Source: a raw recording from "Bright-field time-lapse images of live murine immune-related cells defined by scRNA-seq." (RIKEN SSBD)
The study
The depositors filmed single live mouse cells in bright field (Nikon Ti2-E, 20x objective), then isolated each with an automated cell picker and profiled it by single-cell RNA sequencing, which gave its type. One set covers three cell lines (T cell, leukemia, hematopoietic progenitor); the other, which includes this movie, covers primary peripheral blood mononuclear cells (CD4+ T, CD8+ T and B cells).

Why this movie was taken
It is one recording of many in a collection linking label-free images of live cells to sequencing-defined types; it was not chosen for a particular event. It shows one primary B cell, with no treatment, stimulus or control recorded; medium, temperature and substrate are unknown. Greyscale is transmitted light in one focal plane; brightness is optical contrast that depends on focus, not a reporter. There are 30 frames, 1 min apart, 0 to 29 min. The 32 x 32 µm crop was enlarged 4x (0.08 µm per pixel as shown), with fixed contrast and no frames dropped or averaged. The crop appears re-centred on the cell in each frame (inferred), so travel cannot be measured. Any other cell in view is of unknown type.

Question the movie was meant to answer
What do the outline, size and internal bright-field texture of this B cell look like over 29 min, and do they change?

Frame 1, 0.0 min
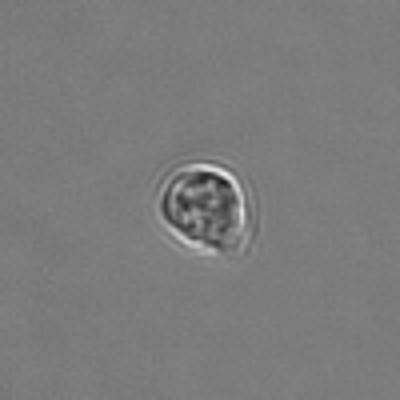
This is a single mouse B cell from peripheral blood, and it looks like a small, probably resting lymphocyte that is polarised rather than spherical. It measures roughly 6.5 by 7.5 µm, the size expected of a quiescent B cell; activated blasts are usually larger. In such cells a nucleus packed with heterochromatin fills most of the volume, leaving a thin cytoplasmic rim with a few mitochondria and ribosomes. The mottled interior probably combines chromatin clumps with overlying organelles, which unlabelled transmitted light cannot separate.

The membrane is held in shape by cortical actin and myosin II. Resting lymphocytes in suspension are typically round, whereas motile ones push out an actin-rich front and contract a rear uropod. Here the smooth, sharply refracting edge runs around most of the cell but gives way at one corner to a paler, low-contrast bulge nearly free of the mottling. That bulge is probably organelle-poor cytoplasm, perhaps a thin lamellipod or a bleb; a single frame cannot say which, or whether it leads or trails.

With no stimulus recorded, the movie asks whether this outline, size and texture hold or remodel over 29 min, before sequencing gives the cell its identity. The largely continuous border suggests an intact cell.

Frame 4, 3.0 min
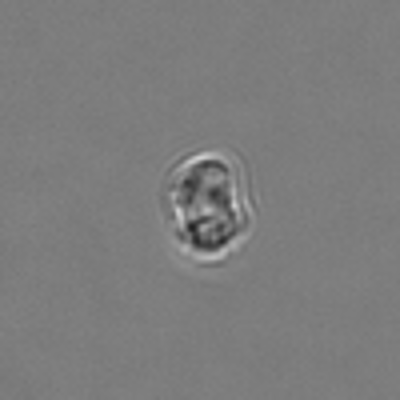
The B cell is actively remodelling its cortex, with a new outline each minute. At 1 min it is an oval of about 8 by 6 µm, and the pale, organelle-poor corner has given way to a broad pale crescent along the same flank. At 2 min the body is flattened opposite a short, thin dark process that emerges near this margin. The process is gone by 3 min, when the cell is elongated to about 5.5 by 8.5 µm and slightly waisted, with a pale fringe still on that side.

The projected area stays roughly similar, so this looks like redistribution of a fixed volume more than growth or swelling. Local actin protrusion and myosin II contraction probably drive it, perhaps squeezing the nucleus at the waist. The pale margin could be a thin lamella that shifts along one flank while the body deforms, though defocus of that edge would look similar; the process could be a brief tail, a retraction fibre or a membrane fold. The coarser, partly divided mottling could reflect nuclear deformation, organelle movement, or the cell tumbling through focus. The waist alone is not evidence of division. Quiescence need not mean an inactive cortex.

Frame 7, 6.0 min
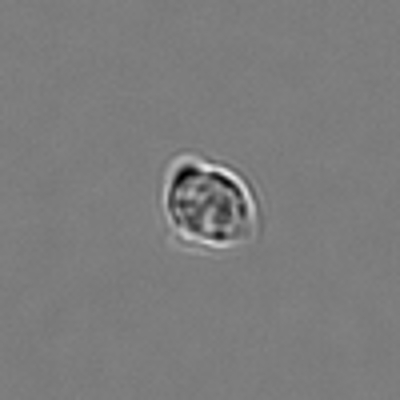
The B cell is switching between compact and elongated shapes within about a minute. It is nearly round with one small pointed corner at 4 min, stretched to about 9.5 by 5.5 µm at 5 min, and compact again at 6 min. The waist seen at 3 min is gone by 4 min, reappears at 5 min nearer one end, and is lost again, so it is a reversible constriction, which argues against cytokinesis. In human leukaemic B cells in culture, round-to-irregular transitions can take under 20 s (PMC3995717), so whole cycles could fall between these frames.

Actomyosin contraction around the cell probably squeezes its contents lengthwise, and relaxation lets it recoil. Tumbling could contribute, but if the narrow 3 min body was round in cross-section, its end-on view should be narrower than the roughly 6.5 µm profile at 4 min. The nucleus presumably deforms too.

At 5 min a pale, organelle-poor cap lies opposite the constricted lobe, but a fainter fringe also borders that lobe, so no single front can be named. By 6 min only a blunt knob and a pale corner remain. The bright spots in the 4 min interior probably reflect a thicker cell or altered focus rather than new organelles.

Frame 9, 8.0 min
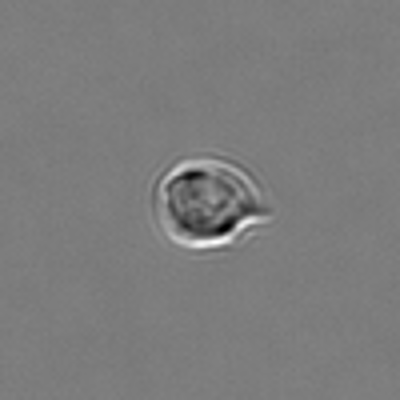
The B cell breaks its compact outline and re-forms within two minutes as a rounded body with a thin tail, the "hand-mirror" shape known from motile lymphocytes. At 7 min it is a shield about 7 by 8.5 µm, with an uneven, lobed margin opposite a tapered point. The small lobes are probably ruffles or blebs, where actin pushes the membrane out or pressure lifts it off the cortex. By 8 min that margin is smooth again, and one point tapers into a process reaching roughly 1.5–2 µm beyond the body.

The process could be a uropod drawn in by myosin II, or a retraction fibre still stuck to the substrate. It points about a quarter turn from the 7 min taper, so the cell either rotated or built a new tail. Like the brief process at 2 min, it does not yet establish a stable axis.

The interior changes from coarse, partitioned mottling to a smoother oval, probably the nucleus rounding as the squeeze eases, though a focus shift would also soften it.

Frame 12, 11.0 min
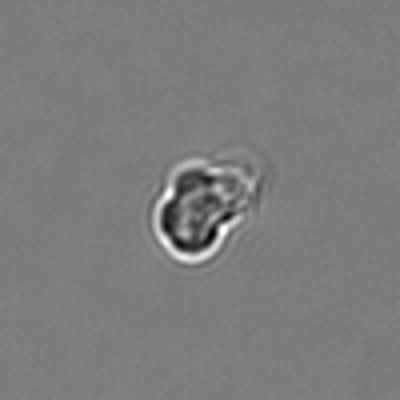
The B cell loses its tail, rounds up, then breaks symmetry again into its most clearly polarised shape so far. At 9 min it is nearly round, about 7 µm across, with no process. By 10 min one end tapers to a short, thin spike. This points about a quarter turn from the 8 min tail but close to the direction of the 7 min taper, so the cell may be reusing a site or axis rather than placing each tail afresh. Rotation between frames could also produce the match.

By 11 min the spike is gone and the cell is about 10 µm long. It has a smooth, strongly refracting lobe at one end and a pale, folded veil with a faint rim at the other, with indentations on both sides between them. The veil is probably a thin, actin-driven ruffle or lamella, or a bleb partly out of focus. Myosin II may be narrowing the middle and pushing cytoplasm toward it, while the bulky nucleus probably stays mostly in the denser part of the body. Earlier waists reversed, so this one is not evidence of division.

The interior goes from ring-like to coarse mottling, probably through nuclear reorientation or changing focus.

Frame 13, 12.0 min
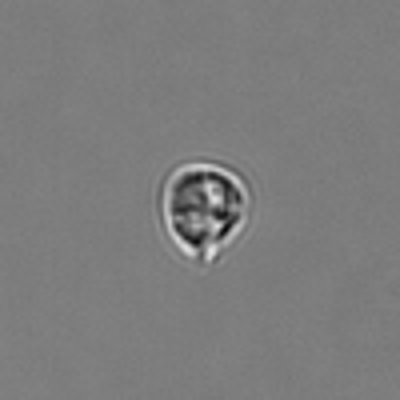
The B cell withdraws its veil and contracts into a compact teardrop within a minute, so the strong polarity at 11 min was another short-lived state. Both side indentations are gone, and the cell shortens from about 10 µm to roughly 6.5 by 8 µm. The third reversal of a waist further weakens any case for cytokinesis. The smaller profile probably means that the cell has become thicker as it rounds, rather than losing volume: actin in the veil disassembles, or a bleb is pulled back, while cortical tension gathers the contents.

The cell now tapers to a short, blunt tip, lying roughly opposite the lost veil and almost exactly where the 10 min spike pointed, although no spike showed at 11 min. A contractile rear, or a point held by the substrate, could come and go at one site; a retraction fibre, a membrane fold or a chance rotation is equally possible.

The interior is more sharply divided by dark bands and bright patches. A thicker cell, a refolded nucleus or a focus change could each explain this; it does not show chromatin condensing.

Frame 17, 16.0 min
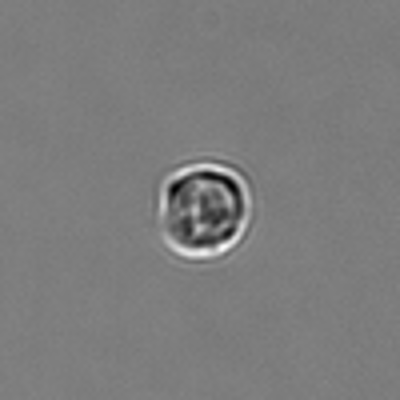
The B cell stays mostly compact over these four minutes, broken by one brief protrusion that is taken back within a minute. At 13 min it is nearly round, about 7 µm across, with a thin spike of roughly 1 µm about a quarter turn from the 12 min tip. Either the cell rotated or that tip was withdrawn and another formed, so a fixed contractile rear remains unsupported.

By 14 min the spike is gone and the cell is an unwaisted oval, about 6.5 by 8 µm. At 15 min a pale, folded cap bulges past a notch at one end, like a smaller version of the 11 min veil. Actin may be pushing out a ruffle, or pressure inflating a bleb, before cortical tension restores the almost round cell at 16 min.

The dense interior stays behind the cap, probably because the nucleus is too bulky to enter it. Its shift from ring-like to blocky mottling could be nuclear rotation or focus.

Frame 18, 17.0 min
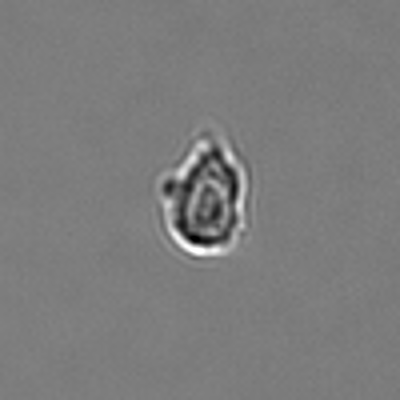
The B cell breaks its round shape again within a minute. It draws out into a teardrop about 9.5 by 6 µm, with one tapered end, one broad rounded end and no waist. The projected area stays similar, so this again looks like redistribution, probably by cortical tension squeezing the sides while the membrane yields or is pushed out by actin at the tip. The tip's faint edge suggests it is thin or above or below focus; whether it leads or trails cannot be told.

The cell also carries a dark knob, about 1 µm across, on one flank and a much smaller irregularity on the other. The knob could be a bleb, a fold or short process seen end-on, or an attached particle. One knob is not evidence of apoptosis.

The blocky mottling gives way to nested outlines that follow the teardrop. The nucleus probably stretches along with the cell, although changed thickness or focus could produce similar contours.

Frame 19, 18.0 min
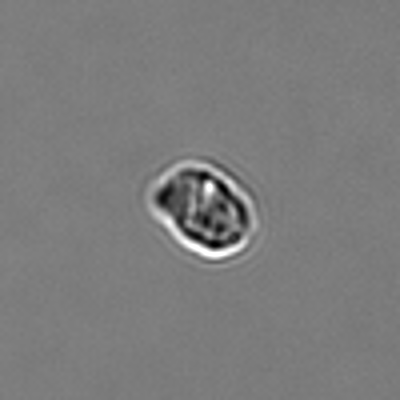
The B cell pulls in its tapered tip and shortens into a smooth, blunt oval, about 8.5 by 6 µm, so the teardrop lasted no longer than its earlier polarised shapes. Cortical tension probably gathered the tip's contents back into the body as its actin support was lost. The long axis has also swung by roughly 60°, so the cell either turned or rebuilt its axis within the minute.

The flank knob has gone, and a broad lobe now projects from about the side where it was, with a shallow indentation at its base. If the cell did not rotate, the knob may have been a bleb or fold that widened as cytoplasm flowed in. If it did, the lobe could instead be the blunted tip, and an attached particle could have detached or moved out of view. The knob's loss, with the border continuous and no further blebs, weakens an apoptotic reading.

The lobe is more uniform than the mottled remainder and set off by a faint line, so it is probably organelle-poor cytoplasm, with the nucleus mostly behind it. The nested contours have broken into dark patches and one bright spot, which could be a refractile vesicle or focusing by a thicker, refolded cell.

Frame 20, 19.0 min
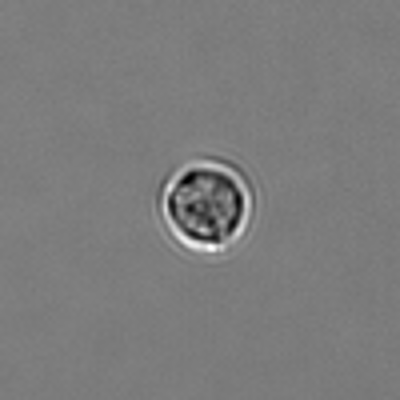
The B cell reabsorbs the broad lobe and rounds up within a minute, going from an oval of about 8.5 by 6 µm to a nearly circular profile about 6.5 µm across. Cortical tension, no longer opposed by local protrusion, probably pulls the cell toward a sphere. The slightly smaller projected area fits a thicker cell, or an elongated one turned partly end-on, without requiring volume loss. The lobe's quick loss fits a reversible bleb or short-lived actin protrusion rather than a lasting front.

The dark rim is now fairly even except for one narrow pale break at the margin. That could be a membrane fold, a small bleb or the remnant of a process seen nearly end-on; with the outer outline still smooth, it is not evidence of rupture.

The 18 min bright spot and the line bounding the lobe are gone, leaving finer mottling throughout. This favours focusing by the folded cell over a persistent vesicle, though an organelle could have moved out of focus. The nucleus probably rounds too.

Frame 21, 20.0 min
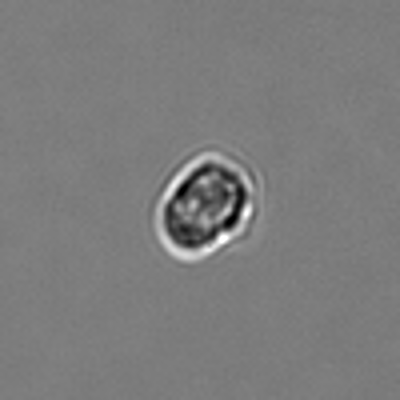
The B cell breaks symmetry again within a minute, lengthening from its rounded 19 min profile to a blunt, angular oval of about 8 by 6.5 µm. The projected area returns to roughly its 18 min value, which supports the view that the cell was thicker or partly end-on at 19 min and had not lost volume. Uneven cortical tension probably flattens the long sides, one of which meets the end at a blunt corner, although tumbling could contribute.

On one flank, beside a shallow indentation, a faint, low-contrast flange extends just beyond the dark rim, on about the same side as the earlier pale break. If the cell did not rotate, that break may have marked a membrane fold or small process that has since spread. The flange could be a thin actin ruffle or a shallow bleb lying out of focus.

Inside, an oval, mottled region is set off from a darker pole, probably the nucleus lying off-centre, though refolding or focus could look similar.

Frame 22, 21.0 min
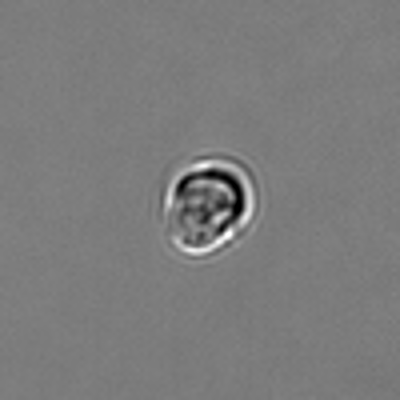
The B cell takes back its flank flange and draws its angular end into a smooth dome, shortening to roughly 7.5 by 6.5 µm. Cortical tension probably evens out the corner as the flange loses its actin support or, if it was a bleb, is pulled in. A shallow flattening remains on the same flank, so the cell probably did not rotate far in the plane.

The cell is now optically lopsided. A thick dark crescent follows the domed half, while the other half has little dark rim and its border fades along the flank opposite the flattening. The dome is probably thicker and steeper-sided, and the faded margin a thin or newly bulging, organelle-poor region; tilt through focus could look the same. The body keeps its size and contrast, so the gap is not evidence of rupture.

The crescent follows the cell edge, which suggests refraction rather than the condensed chromatin of apoptosis. The off-centre oval seen at 20 min is no longer distinct, weakening its reading as the nucleus.

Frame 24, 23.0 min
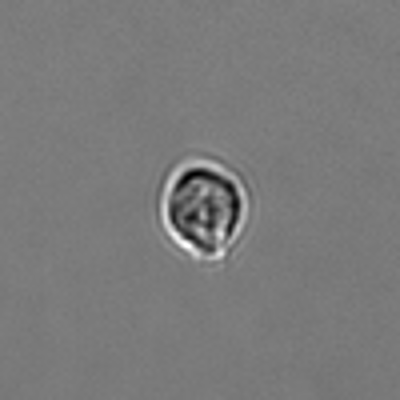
The B cell polarises again, putting out a thin tail and then pulling it back while keeping the taper beneath it. At 22 min its body narrows to a spike about 1 µm long, while a small, pale-edged lobe swells at the opposite end, beyond a shallow indentation. Cortical contraction probably draws in the tail end and pushes cytoplasm into the lobe, which could be a bleb or an actin-driven ruffle. The spike could equally be a short uropod or a retraction fibre.

By 23 min the spike and lobe are gone, leaving a smooth, blunt teardrop of about 6.5 by 8 µm. A pale break in the rim remains at the pointed end, probably the folded remnant of the tail. The taper spans two frames and points within about 15° of the 10 and 12 min tails. A recurring rear or attachment site is therefore plausible, although tails at 8, 13 and 17 min pointed elsewhere and rotation is unknown.

The border that had faded at 21 min is distinct again, which supports tilt or a transient thin margin over damage. The changing dark patches inside probably reflect nuclear deformation or focus.

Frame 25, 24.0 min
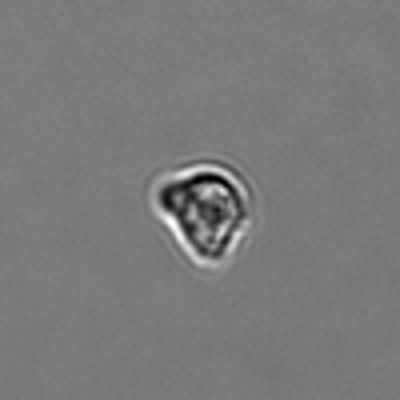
The B cell puts out a blunt side lobe within a minute while keeping the taper it has held since 22 min, so its smooth teardrop becomes a three-cornered shape. The lobe projects about 1.5–2 µm from the broad half, a little more than a quarter turn from the pointed end. It is thick enough to refract as strongly as the body, unlike the pale veil at 11 min. A bleb filling with cytoplasm as cortical tension rises is a likely explanation, but an actin-driven pseudopod would look similar.

The flanks leading to the tip are now nearly straight, as if the cortex is under tension there, perhaps with the tip adhering to the substrate. The pale break at the tip has closed, which fits a folded tail remnant being absorbed.

A dark line separates the lobe from the mottled body, so the nucleus probably stays behind it. The new dark central patch could be nuclear folding or focus.

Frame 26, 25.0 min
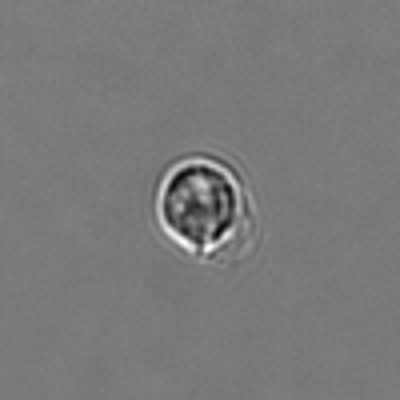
The B cell swaps its thick side lobe for a thin veil on roughly the opposite flank, while the dense body rounds to about 6.5–7 µm across. Cortical tension probably drew the lobe back in, consistent with a bleb or short-lived pseudopod. Membrane and a little cytoplasm then spread elsewhere, unless the cell rotated.

The veil reaches about 1.5–2 µm past the flank and curves round toward the pointed end. It is so faint, with only a thin folded border, that it is probably an actin-driven lamella or ruffle like the one at 11 min; a shallow, organelle-poor bleb is also possible. The body's strong edge continues beneath it, so nearly all the bulky contents, presumably including the nucleus, stay behind. That retained contrast argues against lysis.

The taper persists for a fourth frame, though blunter, and the pale break at its tip has reopened with a narrow dark strand crossing it. My 24 min reading of a tail remnant being absorbed is therefore weakened: this may be a neck or fold joining the veil to the body.

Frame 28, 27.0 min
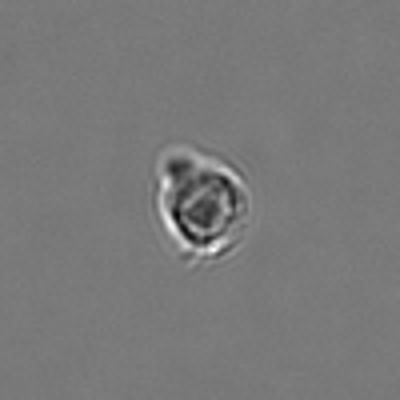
The B cell first lengthens slightly and loses its taper, then gathers itself and pushes out a knob. At 26 min the dense body goes from about 7.5 to 8 µm long while staying about 6.5 µm wide, with a weaker rim and fine, convoluted mottling. The veil now has a distinct edge and encloses a narrow pocket, probably as cytoplasm enters it, but veil and body together cover little more area than a minute earlier. A thinner, relaxed body fits this better than swelling, though a focus shift alone could explain the weaker contrast.

By 27 min the cell has lengthened to about 9 by 6.5 µm. A blurred lobe about 2 µm across has emerged roughly opposite the veil, which has thinned but still leaves a faint margin on the same flank. Contraction probably drives cytoplasm into the lobe as a bleb lying out of focus; a uropod is possible. Short, faint strands near the former taper may be retraction fibres.

Inside, nested rings surround a dark core, perhaps the compacted nucleus behind the lobe, or merely refraction. The largely continuous border and single lobe do not indicate apoptosis.

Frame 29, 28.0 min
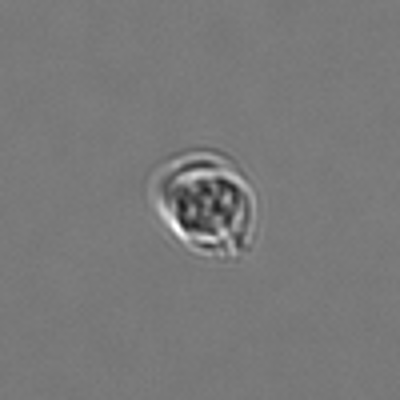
The B cell replaces its knob with a broad, thin cap, and the profile widens to about 8 by 8 µm as the narrow 27 min body relaxes. The cap is a crescent up to about 1.5 µm deep, next to where the lobe was. If the cell did not rotate, cytoplasm in the lobe probably spread sideways under the membrane as contraction eased; a retracted bleb followed by a new actin-driven lamella would look similar. A thinner margin continues along the neighbouring flank, probably the earlier veil or its replacement.

The mottled region, about 5.5 µm across, is now set off by a bright line from this paler margin. That is a plausible size for a lymphocyte nucleus, and its coarse dark patches could be chromatin clumps, though refraction from the body's edge and overlying organelles also contribute.

Roughly opposite the cap, short strands cross a break in the rim. These may be folds or a contracting tail, a possible front-rear axis that one frame cannot establish. The retained contrast argues against lysis.

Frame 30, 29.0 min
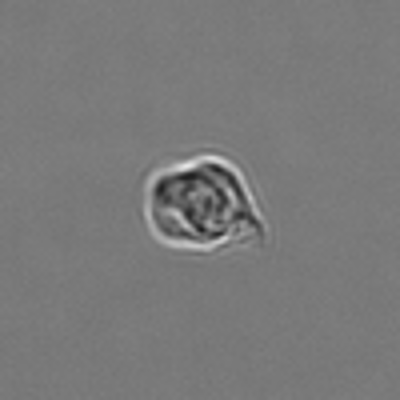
The B cell loses its thin cap and ends the movie polarised, with a broad body about 8 µm across drawn into a tapered tail reaching 1.5–2 µm beyond it. The tail lies within about 30° of the strands that crossed the rim at 28 min, which modestly strengthens the contracting-rear reading. Myosin II may be gathering membrane there, and the fine folds beside its dark strand fit that, but a retraction fibre stuck to the substrate remains possible.

A shallow indentation replaces much of the cap, as if its membrane was drawn in or filled with cytoplasm. A curved line sets off a more uniform lobe on the opposite flank, probably organelle-poor cytoplasm beside the nucleus. This is the broadest profile of the movie, but its rim is pale, so a flatter, more spread cell is likelier than added volume. Convoluted contours replace the sharply bounded mottled region, so its reading as the nucleus remains unconfirmed.

Over 29 min, outline and texture changed repeatedly, without clear sustained growth, division or lysis. The cell was probably resting in size yet cortically active; without travel data, migration cannot be judged.

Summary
This B cell repeatedly breaks its round shape and restores it, usually within one to two minutes. Cortical actin and myosin II probably do the work: contraction squeezes the contents, actin or pressure pushes the membrane out, and tension pulls it back. From a slightly asymmetric oval (0 min), the cell elongated and waisted reversibly (3 and 5 min), formed a hand-mirror tail (8 min), then extended a folded veil beyond a constriction (11 min). It contracted to a teardrop (12 min), stayed mostly compact until 16 min, elongated (17 min), and became nearly circular (19 min). A taper lasted from 22 to 25 min, while a thick side lobe (24 min) gave way to a thin veil (25 min). The veil filled to a pocket at 26 min; the cell pushed out a knob (27 min) and a cap (28 min), and ended with a tail (29 min). The bulky contents, presumably including the nucleus, mostly stayed out of the protrusions. No division or lysis was seen.

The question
The movie answers this partly. Outline clearly changes: compare the veiled cell at 11 min, the circle at 19 min, the three-cornered shape at 24 min and the tailed cell at 29 min. Size is less certain. The compact body is about 6.5–7.5 µm across and the longest profiles reach about 10 µm. Projected area is similarly small whenever the cell is compact (4, 12, 13 and 19 min) and larger when it is extended, with 29 min the largest and 20 min also large. It rises somewhat late, but rim contrast varies too, so growth cannot be separated from flattening or focus, and volume cannot be measured. Texture also changes, from mottled (0 and 19 min) to nested or convoluted (17, 27 and 29 min). One focal plane cannot separate nuclear deformation from rotation or focus, so the nucleus was never securely identified. The activity is not universal in this collection: another B cell from the same plate is as restless, whereas a B cell from a different plate stays nearly round for 29 min.

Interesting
1. The cell makes both thick lobes (24 min) and thin veils (11 and 25 min). This could mean that it uses pressure-driven blebs as well as actin-driven lamellae. Confidence is moderate for two forms, low for mechanism. In Arp3-depleted T cells blebs expand over about 19 s and retract over about 32 s, while control cells showed none (PMC7028084), so one-minute frames would miss most of a bleb's life. Test with an F-actin reporter and membrane dye at seconds-scale intervals, inhibiting myosin II or Arp2/3.

2. Tails and tapers recur toward much the same direction (2, 4, 7, 10, 12 and 22–25 min, and roughly 28–29 min), with exceptions at 8, 13 and 17 min. The cell may keep a weak front-rear axis, or be tethered at one point, while its outline fluctuates. Confidence is low to moderate: there are about ten episodes, and rotation is unknown. Test with uncropped tracks, interference reflection imaging, and ICAM-1-coated versus non-adhesive surfaces.

3. Repeated shape change without evident growth suggests cortical restlessness in a resting-sized cell. Human leukaemic B cells switch between round and irregular forms in under 20 s as an early response to culture (PMC3995717), so plating itself may provoke this. Confidence is low. Test by comparing cells fixed straight from blood with cells filmed at intervals after plating, and check matched sequencing for activation genes.

